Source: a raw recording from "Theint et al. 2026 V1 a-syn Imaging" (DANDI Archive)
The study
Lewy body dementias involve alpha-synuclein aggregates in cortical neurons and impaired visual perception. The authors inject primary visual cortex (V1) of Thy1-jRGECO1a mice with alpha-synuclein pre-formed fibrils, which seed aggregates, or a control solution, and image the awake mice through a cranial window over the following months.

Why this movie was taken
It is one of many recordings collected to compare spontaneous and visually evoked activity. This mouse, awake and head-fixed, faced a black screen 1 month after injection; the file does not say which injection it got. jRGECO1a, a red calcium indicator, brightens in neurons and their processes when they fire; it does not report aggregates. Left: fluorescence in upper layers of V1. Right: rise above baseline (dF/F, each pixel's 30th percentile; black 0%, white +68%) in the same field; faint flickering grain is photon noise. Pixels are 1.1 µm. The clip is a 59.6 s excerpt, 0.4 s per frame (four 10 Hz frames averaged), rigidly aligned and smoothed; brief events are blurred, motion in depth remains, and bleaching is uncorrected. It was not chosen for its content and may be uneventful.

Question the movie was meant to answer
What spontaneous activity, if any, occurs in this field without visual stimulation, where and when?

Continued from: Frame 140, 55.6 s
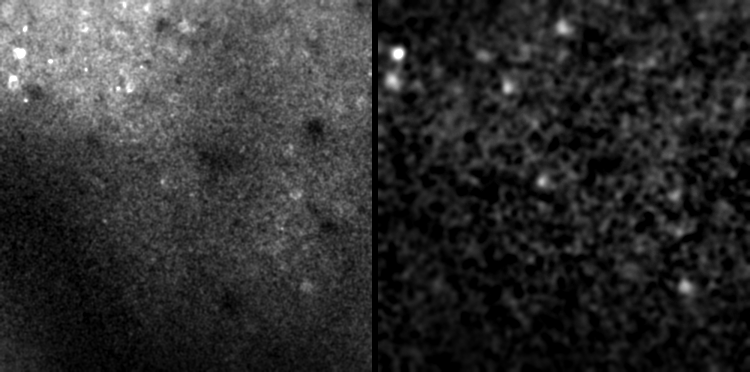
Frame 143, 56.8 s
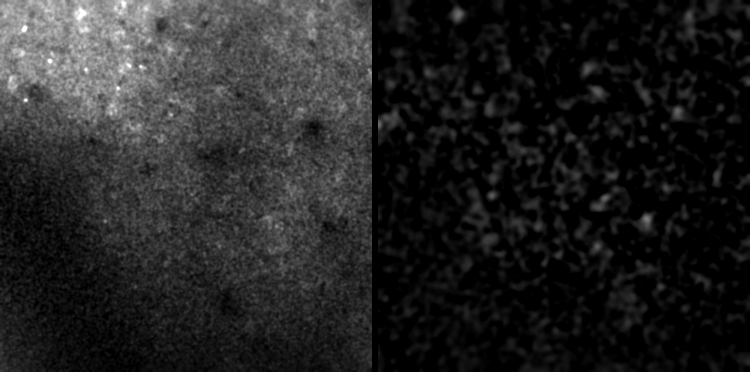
V1 activity passes from the left-edge pair to a large, mostly right-sided group, which then collapses within one 0.4 s frame. The two left-edge neurons stay bright at 56.0 s while the mid-field cell of 55.6 s is lost and the lower-right soma fades. By 56.4 s both left-edge cells are dimmer, the upper one having lost more, consistent with bursts ending at different times.

At 56.4 s more sites are active together, eleven by a strict count, than at any earlier moment. Several lie across the upper field, among them the upper-left ring of 23.6 s, and a mid-right site is brightest. Its irregular, forked outline is wider than most somatic signals here, so it may be a bursting neuron with proximal dendrites, or touching cells. The same site fired at 52.0 s, which supports a real cell or pair. Shared recurrent or arousal-related drive could recruit this group.

By 56.8 s only weak traces remain, with the mid-right site still about 40% above its surroundings. The neuropil drops from about 7% above baseline to 1% below it. That neuropil and the many somata peak and fall together favours a brief population event; the mid-right cell's continued decay in place argues against the whole frame being a focus change.

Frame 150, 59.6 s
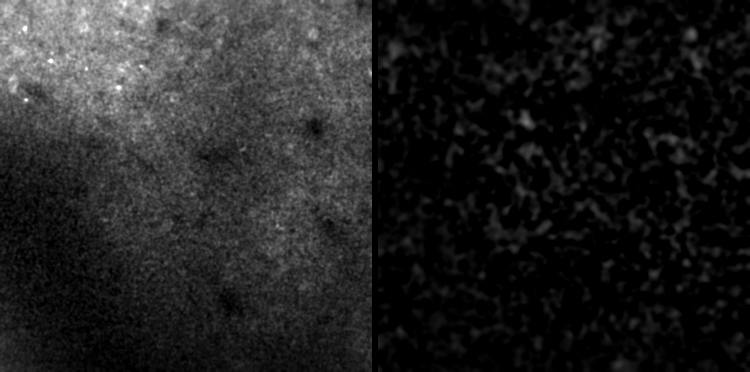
V1 ends the clip in sparse, weak firing, with one neuron clearly active. After near silence at 57.2 s and a faint diffuse lift at 57.6 s, a soma at the upper right edge, active before at 28.8 and 45.2 s, begins to rise at 58.0 s, peaks about 60% above its surroundings at 58.4 s with two weaker neighbours, and stays raised at roughly 40% through 58.8–59.2 s. It is nearly gone by 59.6 s. This outlasts the sensor's decay, so the cell probably kept firing; its small dip and return could be two bursts or noise. At 59.2 s a second right-edge site and the upper-left corner also brighten briefly.

Over the minute, spontaneous activity is best described as brief, scattered somatic bouts, many recurring at the same sites. They are not independent of the diffuse signal: about five sites are active on average in the tenth of frames with the brightest neuropil and about one in the dimmest tenth. Recurrent or arousal-related input shared by the patch would explain this coupling. Movement or optics could contribute to the size of the neuropil swings, which were not checked with a calcium-insensitive marker, and nothing here identifies the injection.

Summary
Pyramidal neurons in mouse V1 excite one another and receive thalamic and arousal-related input, so they can fire without a visual stimulus. Spikes admit calcium, which brightens jRGECO1a; in Thy1-jRGECO1a V1 the signal halves within about 110–180 ms (PMC6181368), so short bursts last one or two frames here. Small and changing sets of somata brightened, mostly for 0.4–0.8 s and occasionally for about 2 s; on average three sites were active at once. More than half of roughly 110 active sites fired more than once. An upper-right ring cell burst at 6.4, 15.6–16.8, 18.4–18.8, 37.6, 44.8 and 51.2–52.8 s, fading in place. Neuropil rose and fell by about 10% across the field, with troughs at 21.6, 32.8 and 44.0 s and peaks at 25.2–26.4, 28.0 and 42.0 s. The number of active somata followed it, from about one in the lowest frames to five in the highest. The largest group, eleven sites, appeared at 56.4 s in a lift and was mostly gone at 56.8 s. Bright puncta and vessel patches did not change with these swings in a way that points to movement in depth, so shared drive is the more likely main cause, though movement and illumination were not recorded.

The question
The movie answers largely. Spontaneous activity occurs throughout the minute as brief somatic transients, about three quarters of them in the upper half of the field and most of the rest at lower right. The dim lower left showed little, but weak expression or shading could hide firing there. The best evidence is recurrence and fading in place: the upper-right ring cell, the right-edge soma (28.4–29.2, 41.6–42.8, 44.4, 47.2–48.8 and 55.2 s), the upper-left corner soma (long spells at 29.2–32.4 and 48.8–50 s), an upper-left soma lit continuously at 28.8–30.4 s, and the lower-right soma (22.8, 38.0, 48.8 and 51.2 s). Firing is sparse but not independent: active cells cluster in time more than chance, and somatic activity tracks the neuropil (correlation about 0.5). Three other spontaneous recordings of this dataset, one from the same mouse, show the same coupling. True silence in the troughs, and the exact size of the neuropil swings, are not established. Injection effects cannot be judged.

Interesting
1. Neuropil and somata rose and fell together, as at 25.2–26.8, 43.2–45.2 and 54.4–56.8 s. Shared recurrent or arousal-related drive could do this; in other mice V1 neuropil fluctuates coherently over at least 200 µm (PMC5519560), and arousal depolarizes V1 (PMC5883328). Confidence is moderate for the coupling, low for its cause. Test by recording running, pupil and face alongside a calcium-insensitive fluorophore and axial motion tracking.

2. A few sites burst far more often than others, including the upper-left corner, right-edge and upper-right ring cells. Firing may be unevenly shared, or these cells unusually excitable or strongly connected. Confidence is high for recurrence, low for the cause. Test by tracking identified cells across sessions, with targeted patch recordings.

3. Neighbouring neurons sometimes seemed to take turns, as lower-right cells did at 22.8–24.8 s and upper-left cells at 34.0–34.4 s. Yet sites within about 50 µm were co-active, or followed one another within 0.8 s, no more often than expected by chance, so these handovers may be coincidences. Confidence in local coupling is low. Test with longer, faster recordings and holographic stimulation of one neighbour.

